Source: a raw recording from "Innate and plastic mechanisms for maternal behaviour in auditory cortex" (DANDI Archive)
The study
Mouse pups away from the nest emit ultrasonic distress calls, and virgin females can learn to retrieve them while co-housed with a mother and litter. The authors image calcium in excitatory or inhibitory neurons of female auditory cortex during tones, pup calls and tempo-morphed calls, to ask how much call sensitivity is innate and how experience and oxytocin shape it.

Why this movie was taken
It is one of many recordings comparing females with different pup experience; nobody chose it for what it shows. It shows the left auditory cortex, in vivo, of EV30, a C57BL/6 virgin female co-housed with a mother and litter. Two-photon imaging of a calcium indicator (type not recorded) in excitatory neurons; a cell brightens as calcium rises with firing. The session name lists calls j1a, j8a and j3a; the notes class j8a as prototypical (most common interval between syllables), j1a and j3a as non-prototypical. Sound times are not stored, so no change can be tied to a call. One grey panel, 230 frames, about 0.26 s apart, 0 to 58.62 s; an excerpt (raw frames 471-704 of 1220). A 5-frame running mean (1.3 s) blurs fast events. Flickering grain is photon noise; motion and bleaching are uncorrected. Fixed contrast; no scale; possibly rotated or mirrored.

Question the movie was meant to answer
Do excitatory neurons in a pup-experienced virgin respond to prototypical and non-prototypical calls, and how do the responses compare?

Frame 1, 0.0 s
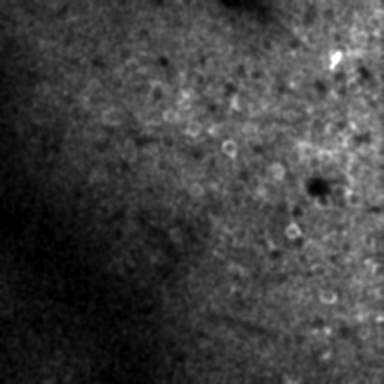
Excitatory neurons of the auditory cortex, probably in layer 2/3, lie here in a dense mesh of their own dendrites and axons. When sound-driven input from thalamus and neighbouring cortex makes one of them fire, voltage-gated channels admit calcium, and the indicator brightens within a fraction of a second, then fades over roughly a second as calcium is pumped out. In other work, such cortex responds sparsely, with few cells driven by any one sound, and responses of virgin left auditory cortex to played pup calls grow during co-housing, until the female begins to retrieve [PMC8387235]. The experiment asks whether this female's cells answer calls with typical syllable spacing and those with altered spacing alike.

Several somata appear as rings because the indicator fills cytoplasm but is excluded from the nucleus, a sign of healthy expression. The grey haze between them is labelled neuropil. Small dark gaps are probably unlabelled interneurons, glia or capillaries, and the large round void is probably a vessel cut in cross-section. The dim side likely lies under a surface vessel or has weak expression, so silence there would mean little.

Most cells look close to rest, but brightness mixes expression with calcium, so one frame cannot establish activity. The brightest compact body could be a strongly active neuron, an overfilled one or autofluorescent material; its behaviour over time should help decide.

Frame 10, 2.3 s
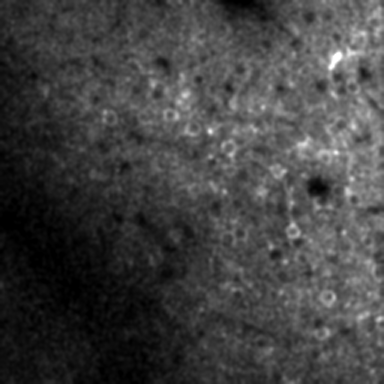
One excitatory neuron probably fires here while the cells around it rest. Between the upper neurons and the dim region, a curved soma rim emerges by 1.0 s, strengthens in place until 2.0 s and is already weaker by 2.3 s, as expected when calcium enters the cytoplasm and is then cleared. The averaging stretches even a brief burst over more than a second, so the true event was probably shorter. A faint cell next to the soma beside the vessel, on its side toward the dim region, also creeps up to about 2 s, which could be weak firing.

The neuropil around and below the vessel brightens by about 3% over the same two seconds. Neuropil pools calcium from many axons and dendrites, so this suggests that input to the area is rising, although a change in blood content or tissue position could contribute.

The cortex itself holds nearly still. The soma beside the vessel and the lower soma seem to switch between filled and ring-like, and the lower soma's upward process seems to come and go, but these flickers are no larger than photon noise would give motionless cells. The brightest body shows no clear decay, which favours overfilling or autofluorescence over a brief burst.

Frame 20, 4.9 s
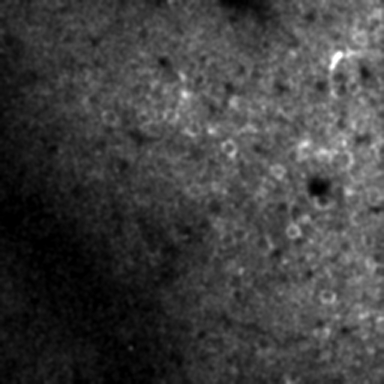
A small neuronal body touching the lower soma now gives a convincing calcium transient. It emerges by 2.6 s, peaks at 3.6 s at more than half above its resting level, and has lost nearly half of that rise by 4.9 s. Its rise over about a second and its slower fall suit calcium entry followed by clearance. It brightens alone while the lower soma beside it keeps its ring, so a shift of focus is unlikely. It may be the cap of a neuron lying mostly outside the plane, or a thick dendrite.

The neuropil brightens around it. Near the upper neurons it climbs by several per cent to a peak at 3.1 s and is back at its starting level by 4.9 s, and the neuropil around and below the vessel peaks with it. Such a shared wave probably reports synchronous input to many fine processes, from sound, arousal or internal activity; no sound time can be matched to it.

Other somata, including the soma beside the vessel and the adjoining pair of rings, vary only within photon noise. The brightest body stays bright and continues into a curved, process-like arc, which favours an overfilled neuron or dendrite over a burst.

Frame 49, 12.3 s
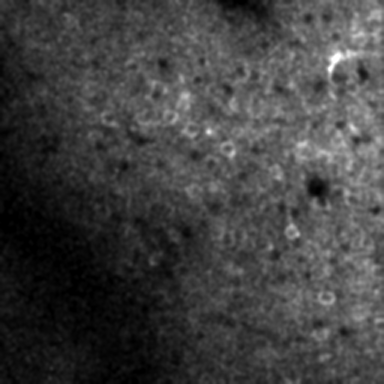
The cortex is mostly quiet, and the calcium raised earlier is being cleared. The small body touching the lower soma returns to its resting level by about 6 s and stays there, completing a rise and fall that a neuron's calcium would give. The faint cell next to the soma beside the vessel also dims slowly, reaching rest by about 8.5 s, then brightens again briefly near 11.3 s, probably with weak firing.

Far from the vessel, toward the dim side, a single dot flares at 6.1 to 7.4 s and again at 10.5 to 11.5 s in the same place. Its size, much smaller than a soma, suggests a spine, a bouton or a dendrite seen end-on, and its return suggests local calcium rather than stray light.

The neuropil stays near rest and only begins to brighten around the upper neurons at 12.3 s. The soma beside the vessel, the ring above the vessel, the adjoining pair and the lower soma's process seem to change outline, but only as much as photon noise would make unchanging cells do. The lack of sustained change implies that most labelled neurons are silent or too weakly active to see. The brightest body persists, again suggesting an overfilled cell or dendrite.

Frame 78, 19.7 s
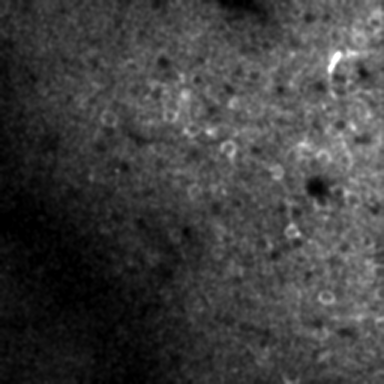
A neuronal process lights up together with the neuropil around the upper neurons, the first activity here shared between a fine branch and its surroundings. Near the border of the dim region, a thin, apparently branching dendrite or axon brightens from 12.5 s, peaks at 13.3 s and is nearly gone by 14.1 s. The neuropil around the upper neurons rises about 10% and peaks at the same moment, falling back by 14.6 s, while the neuropil around and below the vessel hardly changes. Calcium entering many processes together, probably from a volley of input, would do this; a shift of focus would not brighten one part of the field while the cells keep their positions and outlines.

This wave comes about 10 s after the one at 3.1 s. Two waves cannot establish a rhythm, and their reach differs, since the earlier one also covered the vessel region.

The compact spot above the vessel tightens around 14.3 to 15 s, a change only just above noise. The brightest body thickens where its branches meet at 17.9 to 18.9 s, then recovers. A modest calcium rise or a slight movement could explain that, but its persistent, elongated form still suits an overfilled process better than a firing soma.

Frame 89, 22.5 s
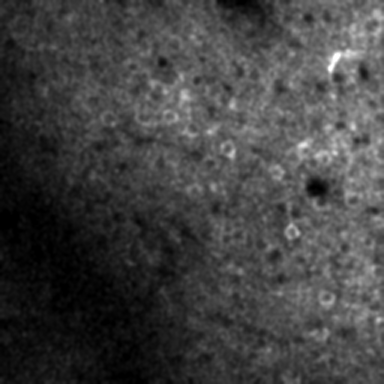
The cortex rests for most of this stretch, then begins to stir at its end. From 19.7 to about 22 s the neuropil stays within about 1% of its resting level and no soma rises clearly above noise. By 22.5 s the neuropil brightens by about 5% around the upper neurons and by 3 to 4% around and below the vessel, too widely and too evenly for one cell's firing, so input to many fine processes is probably starting to arrive. No soma has followed it yet.

The soma beside the vessel, the lower soma with its upward process and the adjoining pair of rings are the same cells in the same places as before. Their changing crispness is within photon noise and does not show that the tissue moved or revisited a depth. The compact spot above the vessel varies no more than other steady cells. The brightest body's upper part persists, still favouring overfilling or autofluorescence.

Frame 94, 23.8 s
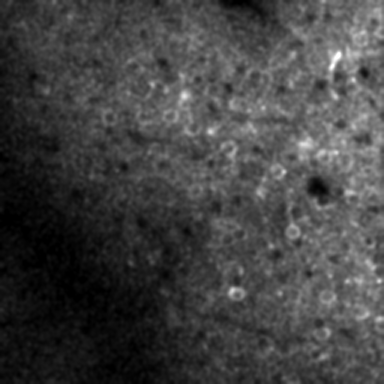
A single soma below the vessel, well separated from the lower soma, now fires clearly enough to double its brightness. It is at rest at 22.3 s, faintly outlined by 22.8 to 23.0 s and by 23.8 s has one of the brightest rims in the field around a darker nucleus. Calcium filling its cytoplasm would produce exactly this, and averaging stretches an abrupt onset into such a ramp. Its neighbours keep their outlines, so entry into focus is unlikely.

The neuropil rises first and widely, by about 10% around the upper neurons at 23.3 s and 7% below the vessel at 23.8 s. By 23.8 s a second cell joins, next to the soma beside the vessel, and a patch near the dim border begins to brighten. A broad input wave recruiting only a few somata would fit sparse coding in sensory cortex.

This is the third such wave, after those at 3.1 and 13.3 s, and the spacing is close to 10.2 s each time. A sound repeated at a fixed interval could produce this, but so could a slow internal or vascular rhythm, because vasomotion in awake mouse cortex also peaks near 0.1 Hz [PMC12361817]. Without sound times, the regularity is only suggestive.

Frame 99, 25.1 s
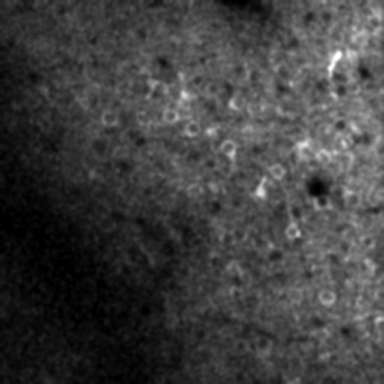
Three cells now overlap in a short burst of activity, each with its own timing. The soma below the vessel dims in place from 24.1 s and is close to rest by 25.1 s, completing a rise and fall that fits a burst followed by calcium clearance. Its ring breaks up only as its signal sinks into the noise.

A neuron next to the soma beside the vessel takes over. It brightens from a faint smudge into a solid triangular body with a tapering process, roughly doubling its brightness by 24.6 to 24.8 s. The shape suggests a pyramidal cell whose soma and proximal dendrite both fill with calcium. This is the same cell that was faintly bright in the first seconds. Farther off, near the dim border below, a third body nearly doubles between 23.8 and 24.6 s and halves by 25.1 s.

The neuropil around the upper neurons is already back at rest by 25.1 s and that below the vessel nearly so, whereas around the triangular neuron it stays raised, partly perhaps from that cell's own processes. Firing that begins within about a second of a broad input wave and outlasts it suggests that the input drove these cells, but the order alone cannot prove it. The lower soma and its process stay as they were.

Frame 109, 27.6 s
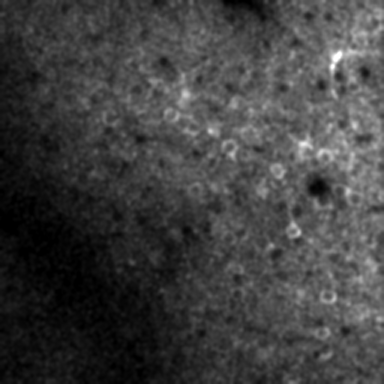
The triangular neuron is probably clearing the calcium from its burst. Its body and tapering process dim smoothly from 25.1 s to 27.4 s, losing more than half of their extra brightness over about two seconds, and the cell is still above rest by 27.6 s. A gradual fall in place is what calcium extrusion would give. It is slower than the fall of the soma below the vessel, so the triangular neuron may have fired for longer, or a few further spikes may be slowing the decline.

The neuropil is close to rest around the upper neurons and slightly raised around the vessel. The soma beside the vessel, the lower soma and its process flicker only within noise. The whole field slides sideways a little near 27 s, by a small fraction of a soma's width, which is too little to make a soma vanish.

The brightest body joins a sideways branch as well as the arc below it. This branching favours an overfilled process, probably a dendrite, over a lone autofluorescent body.

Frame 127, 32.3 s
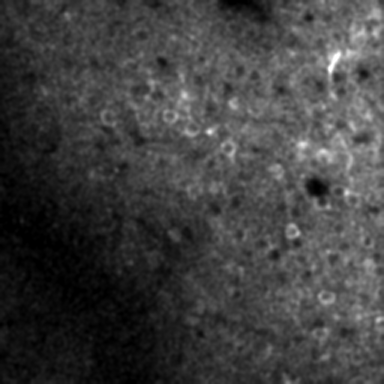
The triangular neuron fires again before it has recovered from its first burst. From about 27.9 s its body and the process reaching toward the soma beside the vessel brighten a second time, peaking at 28.2 to 28.4 s at about three-quarters above rest, and the cell is back near rest by 29.7 s. It lights up with the same shape in the same place while the lower soma and the soma beside the vessel keep theirs, so renewed calcium entry explains this better than a second pass through focus.

The neuropil around and below the vessel brightens by about 4% with it at 28.4 s, and the neuropil near the upper neurons follows at 29.2 s. This weaker wave falls outside the roughly 10 s spacing of the three earlier ones, so this activity may be spontaneous, or driven by something other than whatever caused those. The soma below the vessel rises faintly near 31 s, a small response at most.

The cortex is then quiet to 32.3 s. The ring above the vessel blurs and sharpens only within noise, and the brightest body's shaft stays bright, as expected of an overfilled process.

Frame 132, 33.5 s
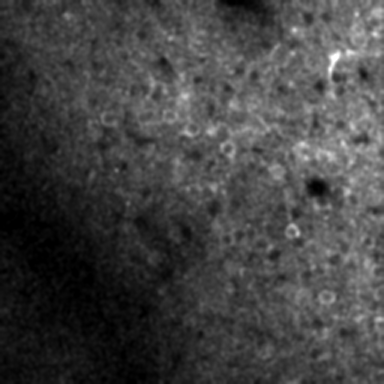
Another wave of calcium spreads through the neuropil around the upper neurons. It climbs from rest at 32.3 s to about 8% above it at 33.5 s, while the neuropil around and below the vessel rises by only 2 to 3% or less. A thin, straight process, probably a dendrite, stands out within the brightening region from about 33.0 s and is clearest at 33.5 s. A small dot farther up, away from the vessel, also begins to brighten. Synaptic input arriving on dendrites would light such branches together with the haze around them.

This is the fourth wave on the same spacing, after 3.1, 13.3 and 23.3 s. Its reach resembles the wave at 13.3 s, confined to the upper neurons, rather than the more widespread waves at 3.1 and 23.3 s. If a sound is repeating, different sounds might drive different patches, but nothing here identifies the sound.

No soma fires with this wave. The compact spot above the vessel and the ring well below the vessel stay at rest, and the lower soma's process and the brightest body's branches vary only within noise.

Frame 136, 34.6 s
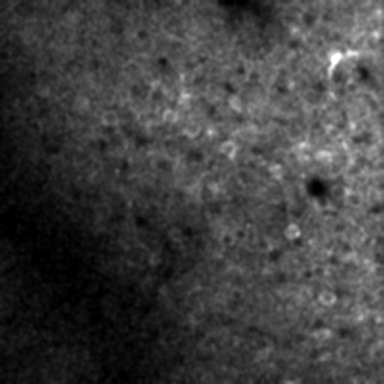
The neuropil wave dies away as calcium is cleared from the fine processes. Around the upper neurons it falls from about 8% above rest at 33.5 s to rest by 34.6 s, a decline within about a second that suggests a brief volley of input rather than sustained drive. The straight dendrite-like process fades with it and is lost by 34.6 s. The small dot farther up peaks at about 34.0 s, roughly a third above rest, and then dims, so calcium there lasts slightly longer than in the haze.

No soma follows the wave with firing I can separate from noise. The lower soma's centre fills slightly without the cell as a whole brightening, at the edge of what photon noise can do. One soma of the adjoining pair is marginally brighter by 34.6 s. Input that moves the neuropil but not the cell bodies would fit subthreshold drive, or axons whose somata lie elsewhere.

The brightest body keeps its shaft and sideways branch, again as expected of an overfilled process.

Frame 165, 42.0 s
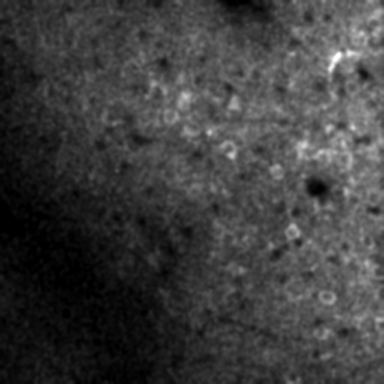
The cortex is mostly at rest for these seven seconds. The soma beside the vessel, the lower soma, the adjoining pair and the ring well below the vessel all keep steady brightness, and none shows a rise and fall above noise, so they are probably firing little or not at all. Averaging could hide brief, weak responses.

One modest event breaks the calm. The neuropil below the vessel brightens by about 4% near 40 s, with little change around the upper neurons, and is back at or below rest by 42.0 s. In the same seconds a small body among the upper neurons flares from 39.9 to 41.0 s at up to about 40% above rest. This activity is off the roughly 10 s spacing of the larger waves, which suggests spontaneous activity.

A different, smaller triangular neuron among the upper neurons seems to change from a faint oval to a solid triangle by 42.0 s, but its total brightness does not change, so this is photon noise redrawing a resting pyramidal cell. The brightest body is unchanged.

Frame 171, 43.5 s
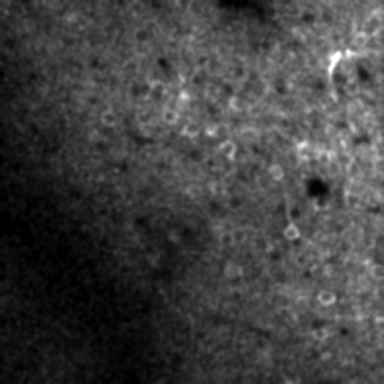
A new wave of calcium is building in the neuropil around the upper neurons. From slightly below rest at 42.0 s it climbs to about 7% above by 43.5 s and is still rising, while the neuropil around and below the vessel only returns to rest or just above. The wave arrives on the roughly 10 s spacing of the four before it, and its restricted reach resembles those at 13.3 and 33.5 s. Repeated input to the same patch of cortex is the simplest neural reading, though a slow vascular rhythm could also recur.

No soma fires with it so far. The small triangular neuron seems to hollow out and the lower soma seems to send up a longer process, but neither changes more than a resting cell would under photon noise. The process is a lasting part of that neuron, probably a dendrite, whose visibility varies from moment to moment. Firing strong enough to fill it with calcium should usually brighten the soma too, and that does not happen.

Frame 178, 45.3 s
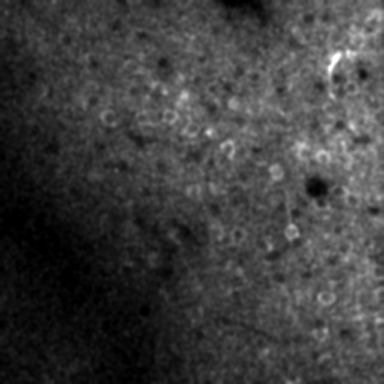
The neuropil wave around the upper neurons peaks and clears quickly. It reaches about 11% above rest at 44.0 s, the strongest so far, and is slightly below rest by 45.3 s, while the neuropil around and below the vessel changes by only about 1%. A shared rise and fall within about two and a half seconds suits a brief volley of input to many dendrites and axons. It is the fifth wave near a 10.2 s spacing.

Still, no soma here shows a transient. The cell next to the bright spot above the vessel seems to close into a ring and a soma farther up seems to fill, but these changes are within what photon noise gives unchanging cells. Strong neuropil signals with silent cell bodies suggest either input that stays below firing threshold, or axons arriving from neurons elsewhere. In visual cortex, too, neuropil responds to stimuli more reliably than neighbouring somata do [PMC5519560].

The lower soma's process remains traceable, as expected of a resting dendrite lying in the plane.

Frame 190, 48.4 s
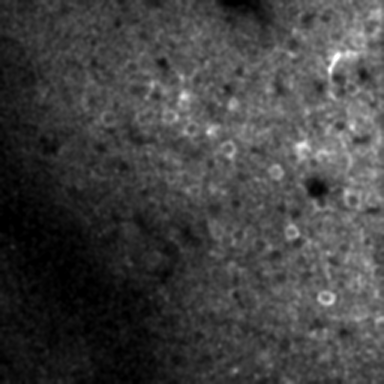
The ring-shaped neuron well below the vessel now probably fires. It keeps the same oval outline and dark nucleus from 45.3 s, stays near rest until 47.6 s, then jumps by 47.9 s and is about 25 to 30% brighter by 48.4 s. Calcium filling its cytoplasm would strengthen the rim without redrawing the cell. At the moment of the jump this cell changes far more than anything else in the field, so a shift of focus is unlikely. No decay is visible yet.

The neuropil around it joins in more slowly, rising from slightly below rest at 45.3 s to about 6% above it at 48.4 s below the vessel, with less change around the upper neurons. A dot farther below begins to brighten at 48.1 s. This activity starts well after the wave at 44.0 s and off the roughly 10 s spacing, so it may be spontaneous.

The lower soma, its process and the cells above the vessel vary only within noise.

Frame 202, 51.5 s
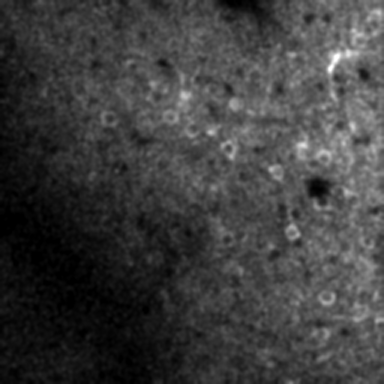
The ring-shaped neuron completes its rise and fall in place, and several small bodies then light up elsewhere. The ring stays bright through 48.9 s and has lost its extra brightness by 49.4 s, while its oval outline and nucleus remain. A plateau this flat, about as long as the averaging window, means that the true brightening lasted about half a second or less. One or a few spikes reported by a fast indicator could do that, but so brief an event cannot exclude a momentary twitch, although no neighbour changed with it.

The dot farther below stays bright until 49.4 s. From 49.4 to 50.7 s two patches among the upper neurons and a third body near the dim border brighten together, by half or more, while the neuropil stays 4 to 6% above rest across the field before falling below rest by 51.5 s. A short run of activity passing from the cells below the vessel to those farther away would fit spontaneous cortical activity, or a late response to something heard earlier.

The soma beside the vessel and the lower soma, with its process, stay at rest.

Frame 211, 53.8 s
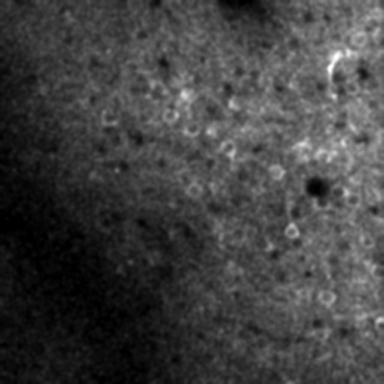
The cortex passes through a quiet dip and then another neuropil wave. At 52.0 s the neuropil lies 3 to 4% below its resting level across the field, perhaps because the preceding activity was followed by inhibition, although a vascular or movement change could also darken it. By 53.8 s it has climbed to about 5% above rest around the upper neurons and 2 to 3% around and below the vessel. This is the sixth wave near the 10.2 s spacing, and it is weaker than most.

No soma shows a transient with it. The ring well below the vessel is at rest after its earlier brightening. The lower soma, with its upward process joining one end, has the form of a pyramidal cell, but its apparent changes from diamond to triangle are within photon noise, as are those of the ring and spot above the vessel. A cell body that holds steady through the wave is probably not being driven to fire by it.

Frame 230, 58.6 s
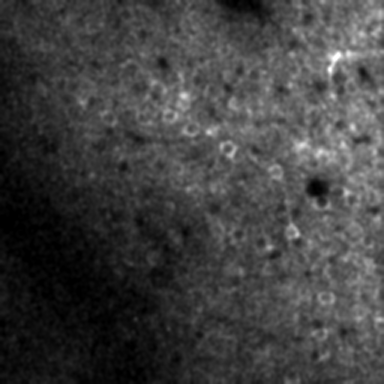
One last small neuronal body fires while the rest of the cortex settles. Beside the lower soma, on the side away from the vessel, it brightens abruptly at 56.3 s, peaks at about 57.3 s at roughly half above rest, drops by 57.9 s and then keeps a faint tail to 58.6 s. The slower tail is what calcium clearance would leave, and nothing around it changes at the same moment, so a transient is more likely than a shift of focus. Its small size suggests the cap of a soma or a thick dendrite.

The neuropil wave around the upper neurons ends by about 55 s, with only a weak rise afterwards. The lower soma's process and the rings toward the dim side seem to come and go, but only as photon noise would make them. The brightest body never goes dark and keeps its branches, supporting an overfilled dendrite.

Without sound times, neither this event nor the others can be assigned to a call, so this excerpt cannot compare call responses.

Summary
Excitatory neurons in auditory cortex admit calcium when synaptic input makes them fire, and the indicator brightens until pumps clear it. Over these 58.6 s the tissue stayed nearly still, and sparse firing appeared in a few cells while most kept steady rims. The flicker of other somata between filled and ring-like, and of processes and capillary-like streaks, was no larger than photon noise. A small body touching the lower soma brightened from 2.6 s and peaked at 3.6 s. The clearest activity ran from 22.8 to 29.7 s: a soma below the vessel doubled its brightness by 23.8 s, a triangular pyramidal-like neuron did so by 24.6 s and fired again at 28.2 s, and a third body joined them at 24.5 s. A ring-shaped neuron well below the vessel brightened briefly near 48.4 s, and a small body beside the lower soma did so at 57.3 s. The neuropil, which pools calcium from many axons and dendrites, rose by 5 to 11% around the upper neurons at 3.1, 13.3, 23.3, 33.5, 44.0 and 54.0 s, close to every 10.2 s, with weaker waves between. The brightest body never went dark and is probably an overfilled, branching dendrite.

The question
This movie does not answer the question, though it shows that the cells were active. No sound times are stored, so no brightening can be assigned to j1a, j8a or j3a. The regular neuropil waves suggest a sound repeated about every 10.2 s, and in another recording from this mouse the neuropil rises most often at the same point of such a cycle; that match was weak in a third. If so, the waves at 13.3, 33.5 and 44.0 s, confined to the upper neurons, might follow different calls from the more widespread ones at 3.1 and 23.3 s, but that is a guess. Only the wave at 23.3 s recruited somata strongly, and much of the other activity, including that near 28, 40 and 48 s, fell off the cycle. Quiet somata cannot be called unresponsive, because noise and the 1.3 s averaging could hide weak or brief responses.

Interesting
1. The neuropil waves recurred near every 10.2 s. The timing is well supported, but its cause is not: calls played at a fixed interval are one reading, and vasomotion, which in awake mouse cortex also peaks near 0.1 Hz [PMC12361817], is another. Sound times, or vessel diameter measured alongside, would separate them.

2. The triangular neuron, which fired twice, at 24.6 and 28.2 s, also brightened in two other recordings from this mouse. I have high confidence that it is an active cell and low confidence that calls drive it. Aligning all its events to each call type would test this.

3. Strong waves at 13.3, 33.5 and 44.0 s came without clear somatic firing. Input below firing threshold or axons from elsewhere could explain this, and in visual cortex neuropil also responds more reliably than nearby somata [PMC5519560]. Labelling axons and somata with separate indicators would tell these apart.

